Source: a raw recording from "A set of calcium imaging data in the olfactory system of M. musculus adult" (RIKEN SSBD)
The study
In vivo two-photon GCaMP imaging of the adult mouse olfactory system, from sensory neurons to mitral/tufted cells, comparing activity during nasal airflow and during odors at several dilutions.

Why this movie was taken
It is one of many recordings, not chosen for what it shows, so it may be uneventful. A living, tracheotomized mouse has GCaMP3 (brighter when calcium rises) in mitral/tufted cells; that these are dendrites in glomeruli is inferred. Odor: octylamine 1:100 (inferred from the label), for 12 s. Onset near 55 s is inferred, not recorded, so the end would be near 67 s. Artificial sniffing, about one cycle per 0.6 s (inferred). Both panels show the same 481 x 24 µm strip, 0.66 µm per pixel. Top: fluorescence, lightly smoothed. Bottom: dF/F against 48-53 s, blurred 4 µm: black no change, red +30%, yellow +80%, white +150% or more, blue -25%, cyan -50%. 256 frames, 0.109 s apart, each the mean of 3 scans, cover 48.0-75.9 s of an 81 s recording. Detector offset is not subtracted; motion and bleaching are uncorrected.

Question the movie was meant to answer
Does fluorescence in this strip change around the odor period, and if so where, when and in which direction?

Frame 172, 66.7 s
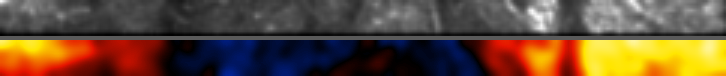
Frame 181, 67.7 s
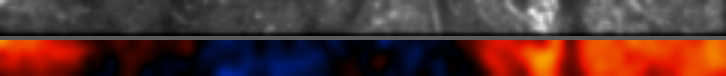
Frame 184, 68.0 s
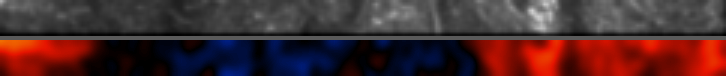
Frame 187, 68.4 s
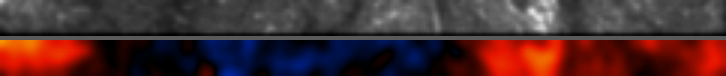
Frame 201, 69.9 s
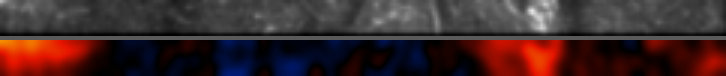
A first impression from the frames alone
Outer neighbour regains calcium after the far patch collapses, rather than only decaying. Seen: its signal sinks to about 30% at 67.7-68.0 s, then climbs to about 55-60% at 69.1 s and stays near 50% on sniff crests until about 70.9 s. Inference: odor that only thins out should give crests that shrink steadily, so the regrowth is not well explained by residual octylamine alone, the explanation favoured in the notes. Release from inhibition when the strong responder falls silent, an OFF response, or recovery of adapted receptors while some odor remains are alternatives. Known: lateral and presynaptic inhibition exist in glomeruli, and OFF responses occur in mitral/tufted cells.

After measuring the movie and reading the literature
One skipped sniff response at odor end
When a 12-second odor puff ends, one patch of smell-relay nerve endings barely responds to a single sniff and then carries on close to its earlier slow fade, in four of four trials of one strip, so the apparent recovery is mostly a one-sniff gap; what causes the gap is untested.

What causes this event cannot be tested here: there is no odor trace, airflow trace, varied duration or blank trial. What follows concerns one patch of presumed mitral/tufted dendrites, in four repeats of one stimulus in what looks like one animal.

The first reader saw the patch at the left end lose calcium as a strong distant responder collapsed, then regain it. This is real in four of four trials. Measured one inhalation at a time, it is mostly a gap. The last three odor sniffs each add on average 0.24-0.27 of calcium signal; the next adds 0.00-0.05, the pre-odor noise level; the following three average 0.25-0.29. With indicator decay removed, the skipped sniff carries 26-48% of the drive predicted from the sniffs before, or 0-59% across plausible decay times. The seven later sniffs average 0.95-1.10 of prediction.

Two results go against calling it only a gap. The first sniff afterwards gives the largest rise in the 62.8-73.3 s window in four of four trials, and its drive is 15-19% above prediction in two of four, more with a longer decay time. A small, brief rebound is possible; a sustained one is not seen. Another patch, x 528-555, does lose drive and regain it slowly over about five seconds, so slow regrowth exists elsewhere in the strip.

Display and averaging do not explain the gap. Each frame is a mean of three scans at 0.109 s, 5.5 frames per sniff, which blurs crests but cannot delete one. Averaging over the patch is not the cause either, since every row and column band shows it. Changing gamma, black level or panel leaves it; image shift in the patch stays within 0.35 pixel in all four trials. The 48-76 s excerpt covers odor end fully.

The long decay fits residual octylamine, which the reader doubted. The gap fits a valve-switching transient best, with brief inhibition at odor end next. A lost inhalation is disfavoured only by two of four trials, in which the patch at x 480-520 responds in that sniff; in the other two its response is within noise. The far patch shows slightly more drive one sniff later in four of four, as a brief odor gap would give, but the amounts are tiny.

The record has no paper text and the source paper was not found. The nearest paper opened, PMC13066794, reports inverted, lasting OFF responses in mouse mitral/tufted glomeruli. What is left as new is one skipped sniff followed by return near the same decay, possibly with a technical cause.

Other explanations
For the later drive: 
1) Release from inhibition when the far patch falls silent, 15%. For: right order; largest rise after the gap in 4 of 4, drive 15-19% above prediction in 2 of 4; R1 rises higher after offset than before in 3 of 4 (0.07 to 0.14, 0.18 to 0.25, 0.11 to 0.18) and unchanged in trial 13. Against: no sustained excess (0.95-1.10), and the left patch first loses drive together with the far patch. 
2) OFF response, 15%. For: begins after odor end. Against: same sniff phase and decay as the ON response. 
3) Recovery of adapted receptors, 10%. Against: full return within one sniff.
For the gap: 
4) Missed or weak inhalation, 15%. Against: R1 responds in that sniff above its pre-odor noise maximum in 2 of 4 trials (13 and 14: 0.20 and 0.23 vs 0.09 and 0.13). For: in 2 of 4 (11 and 15) R1's rise is within noise (0.06, 0.11), and R2 also fails in that sniff in 4 of 4. A fault tied to valve switching would repeat. 
5) Offset inhibition, 25%. For: R1 spared in 2 of 4. Against: cannot be told from a brief odor gap. 
6) Image artefact, <2%: left-patch shift 0.35 px at most in 4 of 4 trials, no repeated frames, gap present in all three row bands and all six column bands.

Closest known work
Nearest: PMC13066794 (opened, passages): two-photon imaging of mouse mitral/tufted glomeruli, OFF responses anticorrelated with ON responses and long-lasting. Same structures and period. Left as new: a gap of one sniff in an ON-responding patch that then resumes near its earlier decay, provided the gap is not from delivery.
PMC6397952 (opened, passages): some mitral/tufted cells signal concentration decrements within a sniff; spikes, no pause and return described. 
PMC3578271 (opened, passages): OFF responses and post-inhibition rebound in juxtaglomerular neurons; different cells. 
PMC4219419 (opened, passages): occasional mitral OFF responses, none in almost 1000 external tufted cell-odor pairs. 
PMC11908152 (opened, passages): non-monotonic concentration responses of mitral/tufted glomeruli, no offset gap seen in the passages read. 
PMC3610170 (opened, passages): apparent offset responses from sniff bursts in awake mice; unlikely here, since the rhythm is steady.

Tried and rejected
Colour-panel decoding as main measure: approximate (palette residual median 4, 90th percentile 18 levels), yet it gives the same gap (0.22-0.45 of prediction). Gray-scale gamma and black level changed: gap unchanged (0.26-0.51). Sniff-phase shift at offset: 0.04 s or less. A far-patch bump at 68.3 s that would show odor returning: drive 0.07-0.17 against -0.01 to 0.10 in the gap sniff, higher in 4 of 4, in the direction of an odor gap, but tiny and sensitive to the assumed decay. R1 as an airflow monitor: rejected, mostly odor-dependent, with weak pre-odor rhythm of 0.013-0.020. Literature searches for a one-sniff gap: none found.

